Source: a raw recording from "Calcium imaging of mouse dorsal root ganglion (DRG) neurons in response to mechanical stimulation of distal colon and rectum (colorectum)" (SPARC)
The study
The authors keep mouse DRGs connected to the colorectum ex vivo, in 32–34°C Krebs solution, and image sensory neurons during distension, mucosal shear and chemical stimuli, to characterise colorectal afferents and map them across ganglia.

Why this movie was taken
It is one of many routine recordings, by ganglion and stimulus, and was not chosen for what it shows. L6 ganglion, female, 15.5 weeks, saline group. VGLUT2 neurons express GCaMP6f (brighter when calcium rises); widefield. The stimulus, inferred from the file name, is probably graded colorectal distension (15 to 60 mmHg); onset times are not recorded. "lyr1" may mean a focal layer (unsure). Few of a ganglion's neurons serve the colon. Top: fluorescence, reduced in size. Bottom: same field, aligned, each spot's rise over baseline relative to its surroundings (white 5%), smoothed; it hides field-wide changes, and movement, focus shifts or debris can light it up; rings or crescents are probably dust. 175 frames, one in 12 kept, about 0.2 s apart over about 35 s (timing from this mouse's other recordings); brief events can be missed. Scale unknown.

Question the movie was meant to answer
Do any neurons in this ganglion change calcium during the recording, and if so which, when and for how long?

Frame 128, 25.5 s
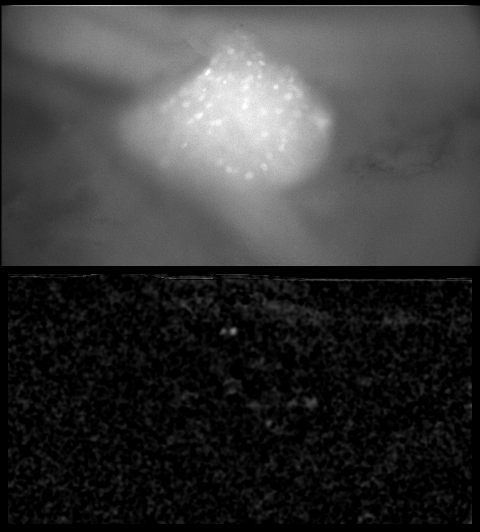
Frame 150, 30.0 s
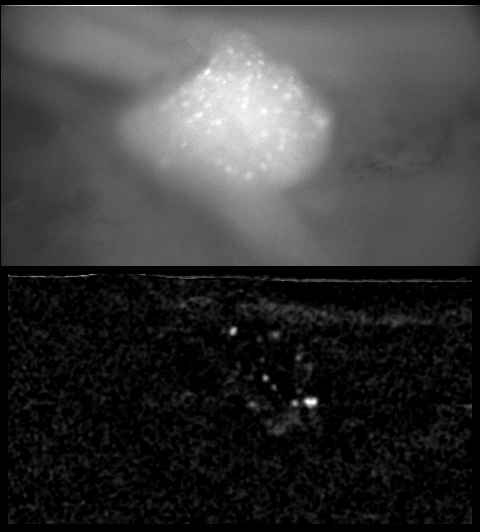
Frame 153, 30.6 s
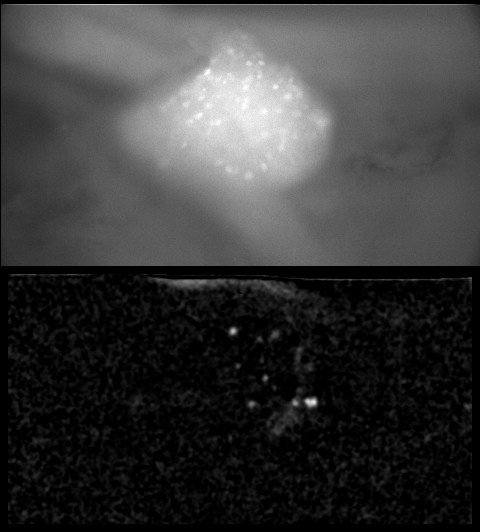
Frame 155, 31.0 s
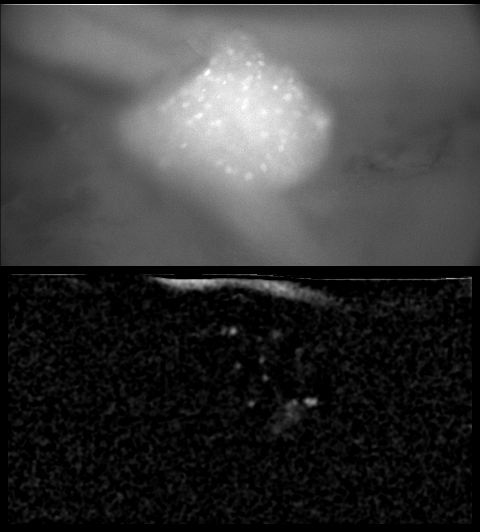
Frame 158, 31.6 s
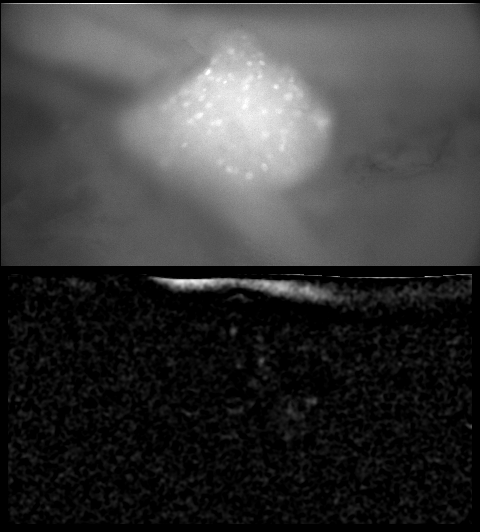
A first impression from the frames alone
Adjacent somata join at different displacement steps while the ganglion holds nearly the same position. Frames and notes: the shoulder neuron answers all four displacements. The outer signal is nearly absent in the first, weak in the second (one lobe), modest in the third and strongest in the fourth, when two lobes separate. Known: colorectal afferents include low- and high-threshold stretch-sensitive classes. Inference: neighbouring cells with different thresholds are recruited by rising pressure. Because the ganglion sits in much the same place in steps 2 to 4, position alone does not grade the signal. Sensitisation by repeated stretch would give the same order and cannot be separated here.

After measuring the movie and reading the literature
Neighbouring gut-sensing neurons join at different distension steps
In one mouse ganglion wired to the large bowel, a sensory neuron responds to all four steps of a probable stretch series while two cells beside it show almost nothing at the first step and join later, and this returns in two further recordings of the same ganglion but not when fluid is run over the bowel lining.

The bowel signals stretch through sensory neurons whose cell bodies are scattered in the dorsal root ganglia; some answer gentle filling, others only pressures in the painful range. The first reader saw spots at the edge of this ganglion brighten late in four stretches, beside a neuron that answered all four, and proposed threshold recruitment.

What cannot be tested comes first. No pressure was recorded and no descending or random series was available, so pressure and step number cannot be separated. Threshold is an inference.

What is seen is solid but small: three cells, one ganglion, one mouse. The shoulder cell rises 5-7% in every hold. The right outer cell shows no clear response at step 1, then 2.6, 4.0 and 4.6%; the left none in two steps, then 2.3 and 4.5%. In two further distension recordings both outer cells again lack a clear response at step 1 and are largest at step 4: 6 of 6 cell-recordings. Only 2-3 of 508 positions in each movie show this pattern, the pair among them each time. None of the three cells answers shear in two movies. The brightest spot near 12.5 s is another, slow source.

Movement is a poor rival. In the main movie and lyr2_1 the ganglion sits within 0.07 px in steps 2-4 while the left cell grows. Yet step 1 moves it about 1 px less, lyr3_2 moves 0.6 px further at step 4, and depth is unmeasured.

Some measurements weaken the story. In lyr2_1 the left cell joins with or slightly before the right, so their ranking fails in 1 of 3 movies. The left cell first responds clearly at steps 2, 3 and 4 in the three runs. Unmixed step-1 values in the main movie are 0.8-1.0%, blank spots reach 0.8% in the repeats, and signals do not fully clear in the rests. Return to near-silence at each run's first step speaks against lasting sensitisation, not against a short-lived one.

The source paper defines low-threshold muscular afferents as answering 15, 30, 45 and 60 mmHg and high-threshold ones only 30 and above. The laboratory's earlier survey, the nearest paper opened, found 34% low- and 18.2% high-threshold muscular cells in L6. The shoulder and right cells fit these classes if the file followed that protocol. What is left as new is this trio and one cell's unsteady first step.

Verdict: a real, repeatable example of known classes; threshold recruitment is most likely, about 80%, and short-lived sensitisation about 15%. Recorded pressure with randomised steps would decide.

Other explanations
1) Short-lived sensitisation, or calcium summing over short rests, within each run: about 15%, untested. For: same order of steps in all three runs; rests incomplete (right cell 2.2% before step 4 in lyr2_1, shoulder 3.7-3.9% in its rests). Against: shoulder cell hardly grows; no clear outer response at step 1 in any run, which speaks against LASTING carry-over only.
2) Movement or focus: about 3%. For: every step moves the ganglion; step 1 moves about 1 px less than steps 2-4 in all three movies; in lyr3_2 step 4 is also 0.6 px further than step 3 (4.56 v 3.97), where the left cell appears; within-hold correlations with position reach -0.69 to 0.69; depth is unmeasured. Against: those correlations change sign between holds; position is flat over steps 2-4 in main and lyr2_1 (within 0.07 px) while the left cell rises; sharpness does not follow the responses; blank spots stay below 0.8%; only 2-3 of 508 positions show the pattern.
3) One cell or spill-over from the shoulder cell: under 3%. Two peaks; different step orders in 2 of 3 movies; the shoulder is already strong at step 1. Detrended fluctuations (r = 0.22, -0.35; about 20 frames each, main movie only) are too few to prove independence.
4) Coupling between neighbouring somata: about 3%, untested.

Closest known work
Nearest opened: PMC6513768, same laboratory and preparation, 791 neurons, graded steps; in L6 34% LT- and 18.2% HT-muscular, HT clustered caudally, LT widespread. Same: LT and HT cells in one L6 ganglion, told apart by step. Left as new: only this particular trio, and the left cell's run-to-run change of first step, neither found in the passages read.
PMC7991386 (opened): source paper; same classes, same steps; no such trio in what I read.
PMC6288476 (opened): review; low-threshold muscular afferents below 20 mmHg and high-threshold ones above 40 mmHg, by nerve recording; nothing on neighbouring somata in the passages read.
PMC3791392, PMC4983623: seen as search results only.

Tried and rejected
Movement tracking, with position, residual and sharpness per hold in all three distension movies: cannot make the pattern in main or lyr2_1; a 0.6 px confound remains in lyr3_2. Blank and quiet-cell controls: one quiet cell dips 1-2% with displacement; blanks reach 0.8%. Census of 508 positions. Reading (289,122) as the shoulder neuron: rejected. My first wording that the left and right cells fluctuate independently and that the right stays level at frames 106-108: withdrawn, since the right also drifts up (3.4 to 4.4%) and the sample is small. Peak search in the other mouse: edge artefacts, unusable.
Processing: the lower panel's baseline subtraction and smoothing cannot have made this, because I measured the upper panel. That panel is reduced in size and, from its black upper border, seems already shifted by whole pixels; reduction may blur the pair together but not create different step orders. Keeping one frame in 12 can hide brief transients, so 'silent' means no sustained rise.

